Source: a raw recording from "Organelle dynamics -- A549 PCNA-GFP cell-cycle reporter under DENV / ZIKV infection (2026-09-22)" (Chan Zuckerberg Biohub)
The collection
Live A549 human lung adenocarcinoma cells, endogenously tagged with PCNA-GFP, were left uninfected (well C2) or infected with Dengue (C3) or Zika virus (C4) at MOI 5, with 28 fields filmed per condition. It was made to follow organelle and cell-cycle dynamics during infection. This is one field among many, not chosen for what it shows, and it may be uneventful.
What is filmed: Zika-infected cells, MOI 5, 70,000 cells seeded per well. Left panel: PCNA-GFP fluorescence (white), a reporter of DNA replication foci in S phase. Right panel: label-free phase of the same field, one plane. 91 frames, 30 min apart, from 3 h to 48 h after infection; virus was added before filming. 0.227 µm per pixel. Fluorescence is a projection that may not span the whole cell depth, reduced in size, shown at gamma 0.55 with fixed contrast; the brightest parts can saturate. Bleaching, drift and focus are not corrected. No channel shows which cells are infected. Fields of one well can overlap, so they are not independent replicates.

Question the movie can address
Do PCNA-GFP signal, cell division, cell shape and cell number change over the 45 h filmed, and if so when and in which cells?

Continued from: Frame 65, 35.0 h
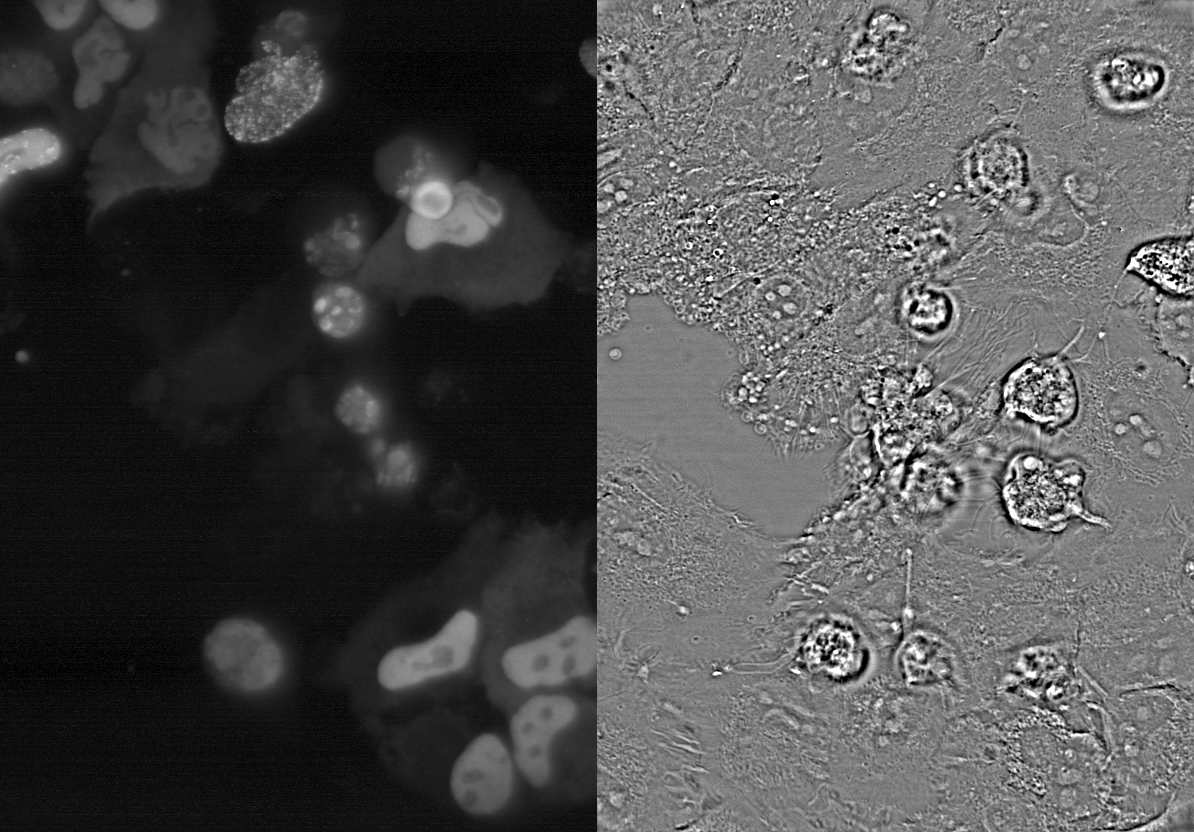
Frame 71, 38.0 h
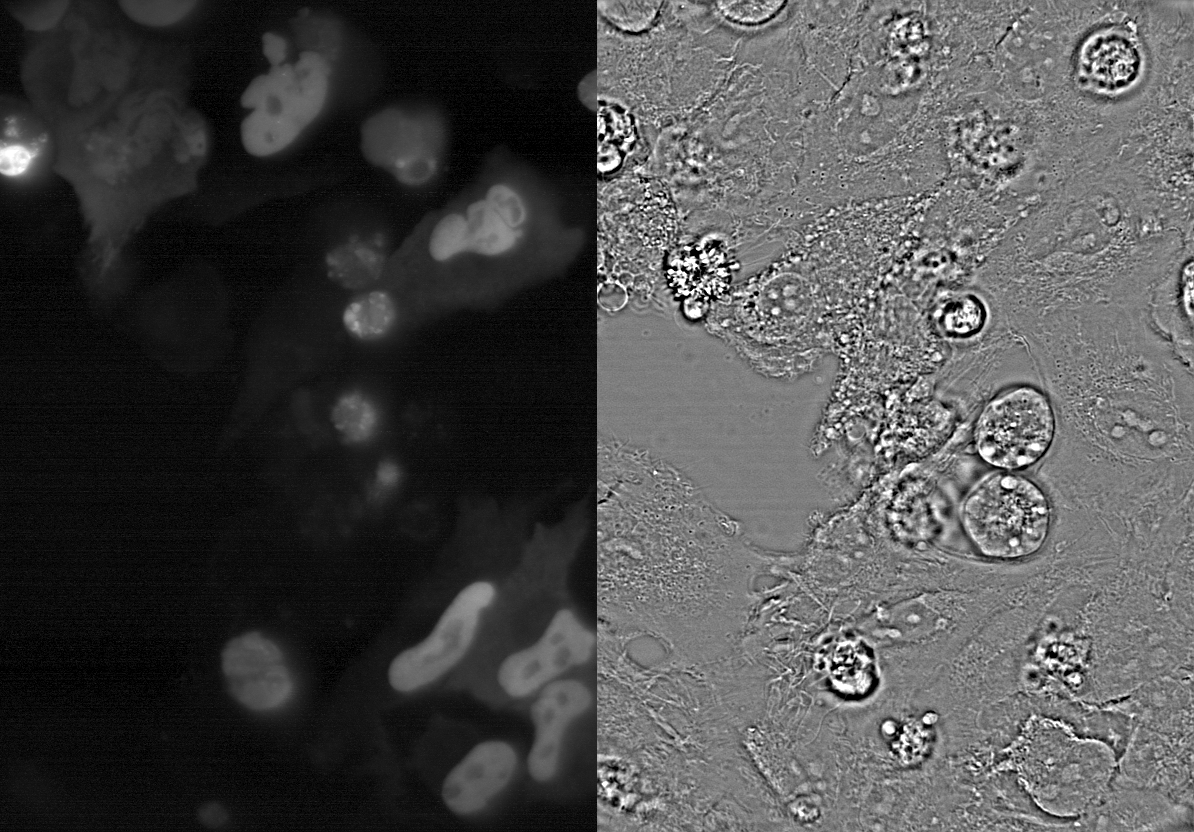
Replication finally ends in the upper nucleus while death spreads around it. Its foci are dense until 37.0 h, nearly gone at 37.5 h and absent by 38.0 h, about 14 h after S-phase entry. Its nucleoli remain visible, so completion is plausible, but the lobed nucleus lost its foci shortly before dying, so its fate will matter.

The lateral-margin cell with a few foci shrinks at 36.0 h and by 36.5 h is a PCNA-bright condensed ball with fragments, as in apoptosis. An untagged cell blebs at 37.0 h and condenses by 38.0 h. The lobed cell's bright ball gives way to dilute PCNA in a swollen body by 36.5 h, and its refractility then fades, consistent with secondary necrosis. The paired untagged cells swell into smooth spheres without dividing, probably losing osmotic control. By contrast, the faint elongated cell at the free edge contracts into a smooth body at 35.5 h and spread, granular cytoplasm is back by 36.5 h, so it recovered and may have divided.

Two upper-margin cells round up, in mitosis or death. The lower daughters show no replication foci 16 h after reforming nuclei, and the bent cluster nucleus none 31 h after its birth at 7 h, suggesting prolonged G1 or cycle exit. The former spindle cell remains a round body with PCNA-poor bands.

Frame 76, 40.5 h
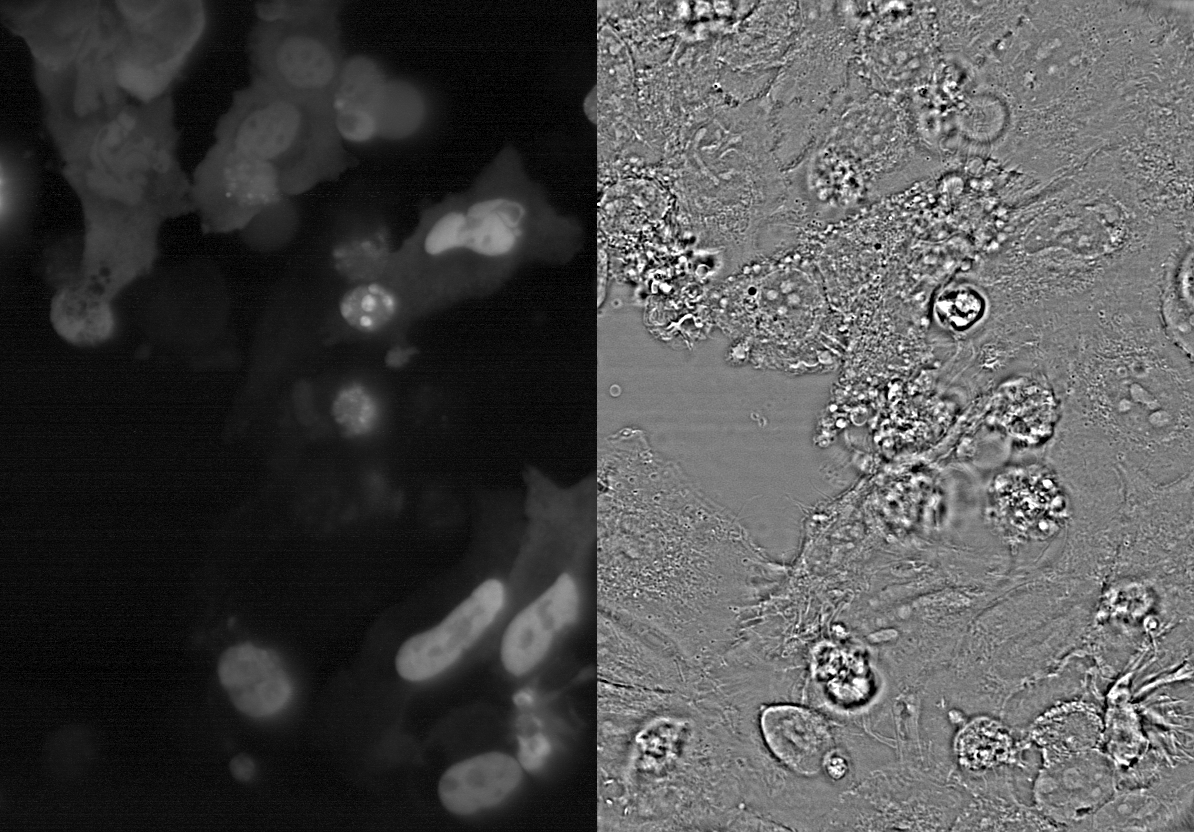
The upper nucleus really had finished S phase: its cell divides despite roughly 14 h of replication and surrounding deaths. Its nucleus is intact at 39.0 h; by 39.5 h the cell is rounded on retraction fibres with PCNA throughout. By 40.0 h two bodies separate, and by 40.5 h both are spreading with PCNA returning to their nuclei. G2 therefore lasted about 2 h at most, so slow replication here led neither to G2 arrest nor to immediate death.

One of the lower daughters does die, about 18 h after its nucleus reformed. Its diffuse nucleus is intact at 40.0 h but is bright fragments by 40.5 h, while the cell retracts on long fibres, consistent with apoptosis outside S phase.

The paired untagged spheres lose their smooth outlines in turn, beginning with the lower at 38.5-39.0 h, and become granular remnants, probably through lysis. At the free edge, a faintly tagged cell's vacuolated tip reaches the apoptotic neighbour, perhaps engulfing debris. The former spindle cell remains undivided after 18 h.

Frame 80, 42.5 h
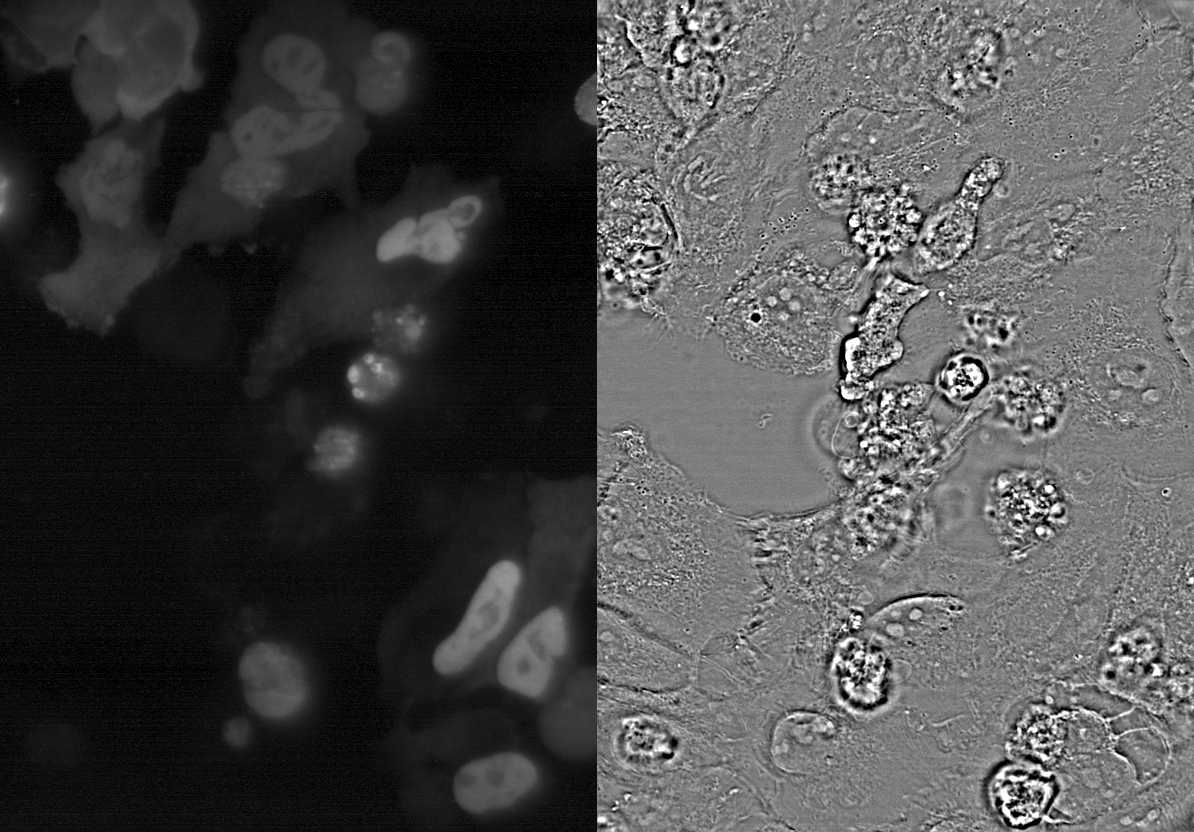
Dying cells now pass from collapse to probable membrane failure within about an hour, while surviving G1 nuclei stay intact. The lower daughter with a fragmented nucleus rounds into a blebbing body by 41.0 h. By 41.5 h its PCNA-bright fragments have given way to dilute PCNA and its refractility has fallen, consistent with secondary necrosis. A balloon of dilute PCNA on an upper remnant disappears between 42.0 and 42.5 h, probably by rupturing or detaching.

Near the free edge, three nearly untagged, granular cells contract in turn. One pulls in by 41.0 h and becomes a tethered spindle by 41.5 h; a second blebs from 41.5 h and forms an angular body by 42.5 h; a third is blebbing by 42.5 h. All are probably starting to die, since earlier spindles mostly did not recover. The faintly tagged cell's vacuolated tip flattens into a lamella by 41.5 h, so it may have been protrusive remodelling rather than engulfment.

The remaining lower nuclei keep diffuse PCNA without foci. The former spindle cell is still a round body after 20 h. I see no clear mitosis.

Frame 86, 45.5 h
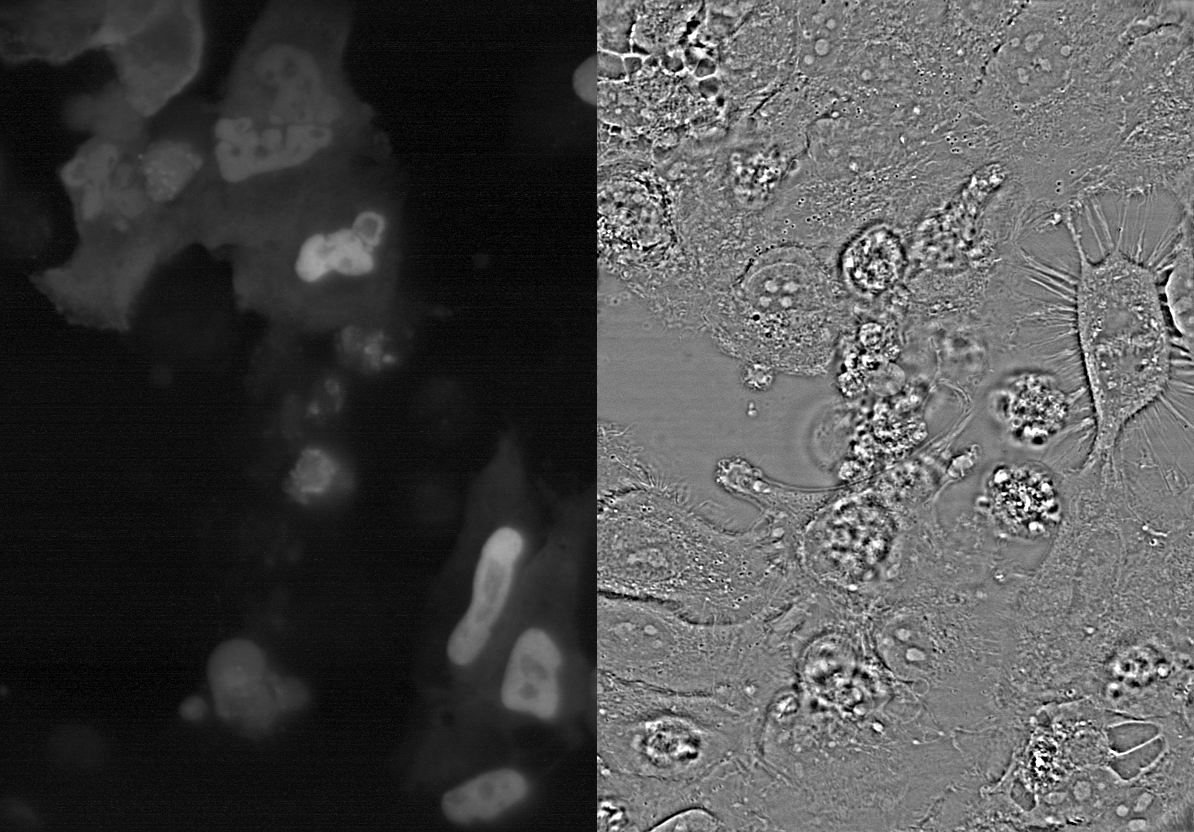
The former spindle cell finally fails. After staying round for about 22 h, it loses refractility by 45.0 h and by 45.5 h is an irregular cluster of swellings holding dilute PCNA. Since it collapsed only 3 h after its own mitosis, this is late membrane failure of a long-persisting apoptotic body, not death from mitotic arrest.

Nearby, a compact apoptotic remnant keeps PCNA-bright clumps to 44.5 h, then loses its phase-bright rim by 45.0 h and most PCNA by 45.5 h, as in secondary necrosis. Of the three granular cells near the free edge, the spindle fades into a low-contrast remnant by about 43.5 h and the angular one by 44.5 h, probably through lysis, while the one blebbing at 42.5 h turns angular by 43.5 h and round by 45.0 h.

An almost untagged spread cell on the lateral side retracts onto long fibres between 45.0 and 45.5 h, still without blebs, so mitotic entry and early death both fit. At the upper margin, large clear vacuoles expand from about 44 h; Zika can cause massive vacuolation in some cells (PMC8835863), though the sign is not specific.

One daughter of the 40 h mitosis has a nucleus deeply segmented into lobes, perhaps uneven nuclear reassembly after a stressed division. The surviving lower nuclei remain diffuse and the strongly bent nucleus stays intact. I see no clear division or new replication foci.

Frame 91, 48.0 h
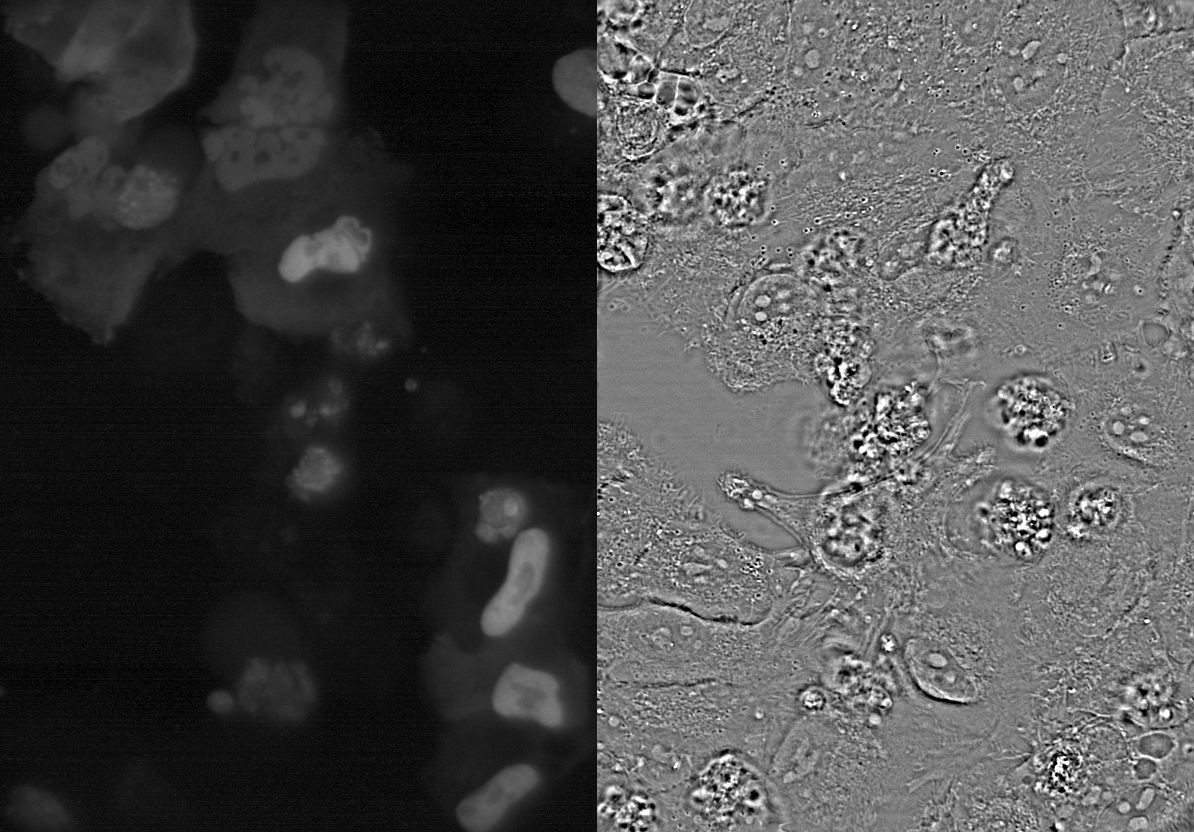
Some untagged cells still appear to divide at the end of the film, while the dying ones pass on to lysis. The lateral cell on long fibres has flattened by 46.0 h, and two adjacent spread cells with distinct nuclei occupy its site by 46.5 h, so it probably divided quickly. A free-edge cell contracts on fibres at 46.0 h, lies beside a second body at 46.5 h and is spread by 47.0 h, which also fits division.

The former spindle cell's balloon fades from 46.0 h, leaving clumped PCNA, as if soluble protein leaks from a ruptured membrane. A round granular remnant loses its bright rim by 46.5 h. At the upper-lateral margin, a vacuolated cell blebs at 47.0 h and condenses.

A PCNA-bearing fragment docks beside the elongated lower nucleus by 46.5 h and moves with that cell, so it may be adhering or engulfed.

Intact tagged nuclei show no clear new foci. The bent nucleus has now gone about 41 h since its birth at 7 h without an S phase, although its sister replicated and died, so it has probably left the cycle. Both daughters of the 40 h mitosis survive with deeply segmented nuclei. Without infection markers, these deaths cannot be assigned to Zika.

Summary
PCNA clamps load onto replicating DNA and are released when copying ends, so nuclear foci mark S phase, and nuclear envelope breakdown spreads PCNA through the mitotic cell. Zika-exposed cells cycled unsynchronised from 3 h. Tagged cells finished S phase, divided and rebuilt nuclei at about 7, 11, 13, 16.5, 21 and 23.5 h, and untagged cells divided among them. Clear deaths began around 15 h in a tagged cluster, and the first struck young daughters: one died about 6 h after its mitosis, two sisters about 5 h after theirs and another about 3 h after. Deaths then involved tagged and untagged cells across the field. Dying cells blebbed and contracted; several later ballooned, lost refractility and released diffuse PCNA, consistent with apoptosis followed by membrane rupture. Cycling did not stop outright: untagged cells divided at 31-33 h, and an upper tagged cell completed roughly 14 h of replication and divided at 40 h. By contrast, the lower daughters formed around 21-22 h showed no foci, and one died at 40.5 h. At 48 h spread cells with intact nuclei persist among many granular remnants.

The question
Partly answered. PCNA changes with cycle stage throughout: foci at 3, 16, 26.5 and 35 h, but no clear foci in intact tagged nuclei at 48 h. Tagged divisions are frequent until about 23.5 h, then rare (one at 39.5-40.5 h); untagged divisions continue at about 25, 31, probably 33 and probably 46-47 h, so division slows more clearly among tagged cells than in the field as a whole. Shape changes most in dying cells; rounded or fragmented bodies are conspicuous by 26.5 h and more widespread by 48 h. Cell number was not counted: divisions add cells, deaths remove them, and drift and field edges confuse a tally. Three uninfected fields suggest a difference: at 22-41 h they held about 1.6-4.7 S-phase nuclei at a time, a second wave, against 1.1-1.7 here, and at 22-35 h refractile material covered about 4-6% of their area against 11% here. By 42-48 h the controls were also at 12-15%, so crowding or ordinary loss contributes. Automated counts, few fields and one well per condition make this suggestive only. Absolute PCNA intensity is unreliable because bleaching and focus are uncorrected. Other work places Zika apoptosis of A549 cells near 48 h (PMC8835863), later than the first deaths here, so Zika's role cannot be assigned from this field alone.

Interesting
1. S phase may lengthen, and G1 clearly can. The upper nucleus kept foci for about 14 h, against roughly 10 h in the earlier lower pair and about 7 h in HeLa cells (PMC3447815). Two sisters born at 7 h diverged: one entered S after about 12 h, still had foci 13.5 h later and died, while the other never showed foci in 41 h. The surviving lower daughters showed none for about 26 h. Replication stress, interferon, crowding or clonal variation could explain this. The timings are firm, the cause a guess. EdU pulses, γH2AX, p21 and Zika envelope staining, compared with well C2, would test it.

2. Several early deaths followed mitosis within hours. One such daughter condensed its nucleus 3 h after birth, rounded, and persisted as an intact-looking body for about 22 h before its membrane failed. Its history rules out mitotic arrest. Whether division makes cells vulnerable or deaths merely sample a dividing population needs lineage counts in infected and control fields, with a caspase-3/7 reporter.

3. Bent and lobed nuclei became common, and the daughters of the 40 h mitosis ended deeply segmented. Zika replication vesicles gather on one side of the nucleus in A549 cells (PMC13288479) and could press on it, but crowding or faulty nuclear reassembly could too, and irregular nuclei were present by 16 h. The shape is clear, the cause a guess. An ER reporter with NS3 or dsRNA staining would test whether indentations coincide with replication compartments.

